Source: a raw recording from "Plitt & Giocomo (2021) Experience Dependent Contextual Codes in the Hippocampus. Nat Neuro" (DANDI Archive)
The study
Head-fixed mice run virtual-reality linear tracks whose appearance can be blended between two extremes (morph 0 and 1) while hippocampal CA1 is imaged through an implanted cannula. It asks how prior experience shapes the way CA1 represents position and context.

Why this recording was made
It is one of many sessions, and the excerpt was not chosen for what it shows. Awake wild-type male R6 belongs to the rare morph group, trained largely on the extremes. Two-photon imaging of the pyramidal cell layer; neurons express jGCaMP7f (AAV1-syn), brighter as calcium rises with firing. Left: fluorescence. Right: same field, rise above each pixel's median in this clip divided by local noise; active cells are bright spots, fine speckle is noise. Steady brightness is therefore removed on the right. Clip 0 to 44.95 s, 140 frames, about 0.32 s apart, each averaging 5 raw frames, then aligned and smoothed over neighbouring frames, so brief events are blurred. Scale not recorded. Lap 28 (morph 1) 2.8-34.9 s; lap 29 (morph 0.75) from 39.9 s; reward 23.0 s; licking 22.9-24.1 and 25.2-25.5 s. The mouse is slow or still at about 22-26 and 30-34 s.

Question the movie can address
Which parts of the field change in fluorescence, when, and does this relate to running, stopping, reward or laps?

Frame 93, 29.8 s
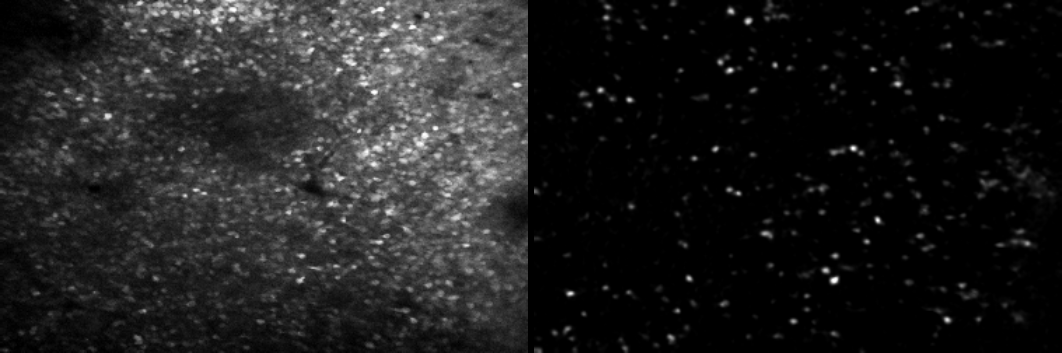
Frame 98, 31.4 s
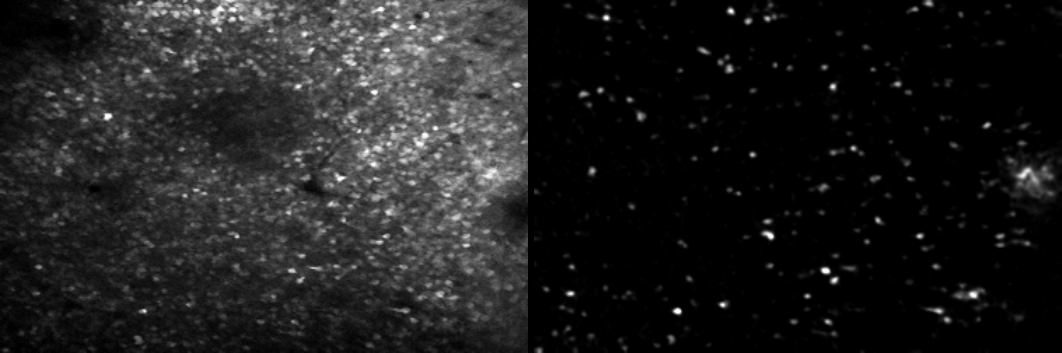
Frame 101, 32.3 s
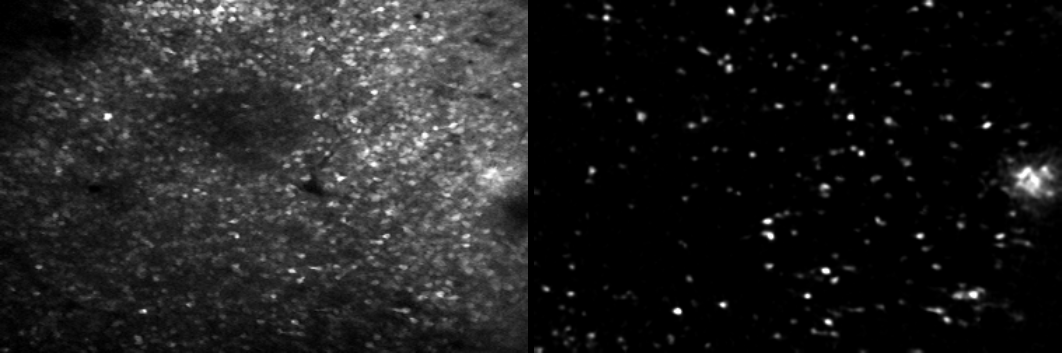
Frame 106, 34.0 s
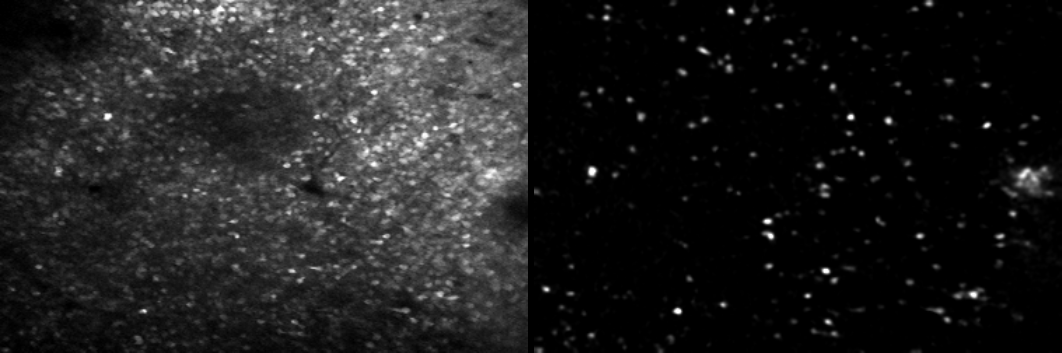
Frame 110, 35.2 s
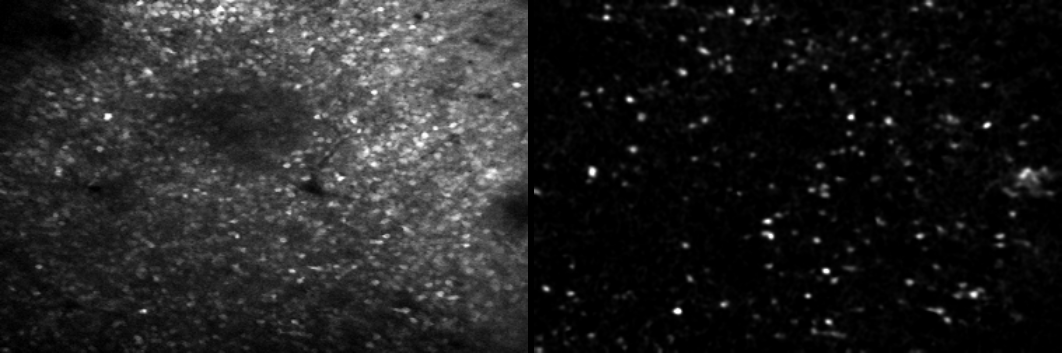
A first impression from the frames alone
A single large, many-branched calcium event fills a bush about eight soma widths across, core first. Seen: from about 29 s a bent core brightens. About 0.7 s later fine processes brighten almost together, and raw fluorescence rises. The event peaks near 32.7 s and fades over seconds in a fixed territory with no travelling edge. Nothing else in the clip has this size or shape. Established: CA1 astrocyte events usually pass from processes toward the soma, and syn-driven indicator can itself cause aberrant calcium waves, though those are larger and travel. Inference: the core-first order, fixed border, vessel contact and soma-like decay fit neither standard description well. A leaky-expressing astrocyte, a dendritic tuft or interneuron arbor, or a small indicator-induced event all remain possible.

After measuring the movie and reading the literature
A bush-shaped calcium flash beside neuron-like spots
While a mouse paused at the end of its track, one patch of fine branches in its hippocampus brightened together for a few seconds; the part that seemed to light first follows the same time course as 11 of 148 other active spots across the field, so it is probably overlapping nerve cells.

A mouse stopped at the end of a virtual track, and one bushy patch at the right edge of its CA1 field brightened for several seconds. This is one event in one movie. It is seen in raw fluorescence, about 56 % above baseline at its peak, with negligible sideways movement and little saturation. It spans 24 pixels at half height and about 50 at its skirt, against 5.5 for an active spot.

What made it odd was a core that lit before its branches. That order is better explained by overlap. The core rises about a second early and is still at about 60 % when the bush is almost gone. Its time course is shared by 11 of 148 active spots elsewhere in the field; none of the 148 matches the bush as closely. When core-like pixels are simply left out, centre and edge reach half height within 0.15 s of each other. Bushes injected elsewhere with outward spread of 20 pixels per second were detected at all three places, so slow outward spread is excluded; faster spread is less certain.

Three results count against a clean story. The faint beginning of the event is earlier at the outer edge, by about 0.9 s at quarter height. A matching spot so close to the bush is expected only 0.04 times by density. And a little spot-like signal remains in the bush itself. The core and the bush may therefore be related after all.

What the bush is remains untested. A dense, compact, finely branched domain, slow to rise after a run, resembles an astrocyte (PMC11089000), and an edge-first start would suit one. A neuronal arbor with its cell body out of plane is a serious rival: the promoter targets neurons, the event is brief, and a fainter patch in this movie peaks at similar track positions on both passes seen. A microwave is unlikely, being much larger and travelling (PMC11265795).

Could processing have made it? Five-frame averaging and 1-2-1 smoothing blur onsets, so order within about 0.3 s is unreliable. Median subtraction cannot make the event, since the raw panel shows it, but the right panel exaggerates its shape by hiding steady brightness. A 45 s excerpt cannot show whether it recurs.

No equally dense event was found in 0 of 5 other movies; four were comparable, and an injected bush of half strength would have stood out. The paper could not be opened. The full session, a depth stack and a marker would settle it.

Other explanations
Neuronal arbor (dendrites or interneuron branches with the soma out of plane), about 30 %. For: neuronal promoter; near-synchronous half-rise; whole-branch dendritic events exist in CA1 interneurons (PMC6428725); the faint patch at (252,456) peaks at about 74 and 66 cm on 2 of 2 passes seen (interpolated), so it may be place-tuned neurites; diffuse patches occur in this mouse's dendritic plane. Against: the fill is denser than the discrete branches of the one clear branched cell seen.

One astrocyte including the core as its soma, about 12 %. For: persistent soma activity outlasting processes is reported (PMC11089000), and the 0.04 chance overlap. Against: the core's exact match to 11 remote spots, and its rise about 1 s before the bush.

Other glia or local neuropil synchrony, about 5 %; no test possible.

Indicator-induced microwave, about 2 %. For: syn-jGCaMP7f in CA1. Against: published waves are 200-300 um wide and travel at 5-25 um/s (PMC11265795); outward spread of 20 px/s or slower is excluded.

Motion, focus or vessel artefact, about 1 %. Lateral shift is negligible; purely local axial motion was not measured.

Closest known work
Nearest: PMC11089000 (passages read). CA1 astrocytes in behaving mice follow past movement over seconds, on average spreading from fine processes to soma; soma activity may outlast processes. Same: region, slow signal after movement. Differs: astrocytes deliberately labelled. Left as new: only one unconfirmed instance in a neuron-targeted recording.

PMC8893713 (passages read): CA1 astrocytes on a virtual track, tuned to position. Same setting; astrocyte promoter, many laps.

PMC11265795 (passages read): CA1 microwaves after syn-AAV indicators, including jGCaMP7f. Same promoter and indicator; far larger and travelling.

PMC6428725 (passages read): CA1 oriens interneuron dendrites, whole-branch and local events. Supports the dendritic rival; identified, sparse branches.

PMC5524333 (abstract opening only, not opened): astrocyte events from microdomains to multi-second global rises including soma and finest processes.

A search on syn-AAV leak into astrocytes returned no direct test.

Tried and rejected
Lateral motion and saturation. Inner-ring lead as evidence of spread: the inner 5 px ring leads (t50 30.4 against about 31.2 s), but this is the core's own signal and goes away both when it is unmixed and when its pixels are left out. The unmixing template was picked from spots resembling the core, which favours the match; hence the template-free repeat. A single nearby spot template and a three-part NMF were used only as guides. 'Strictly simultaneous filling' is withdrawn because of the early outer edge. Search for an equally dense event in five other movies, with injection control.

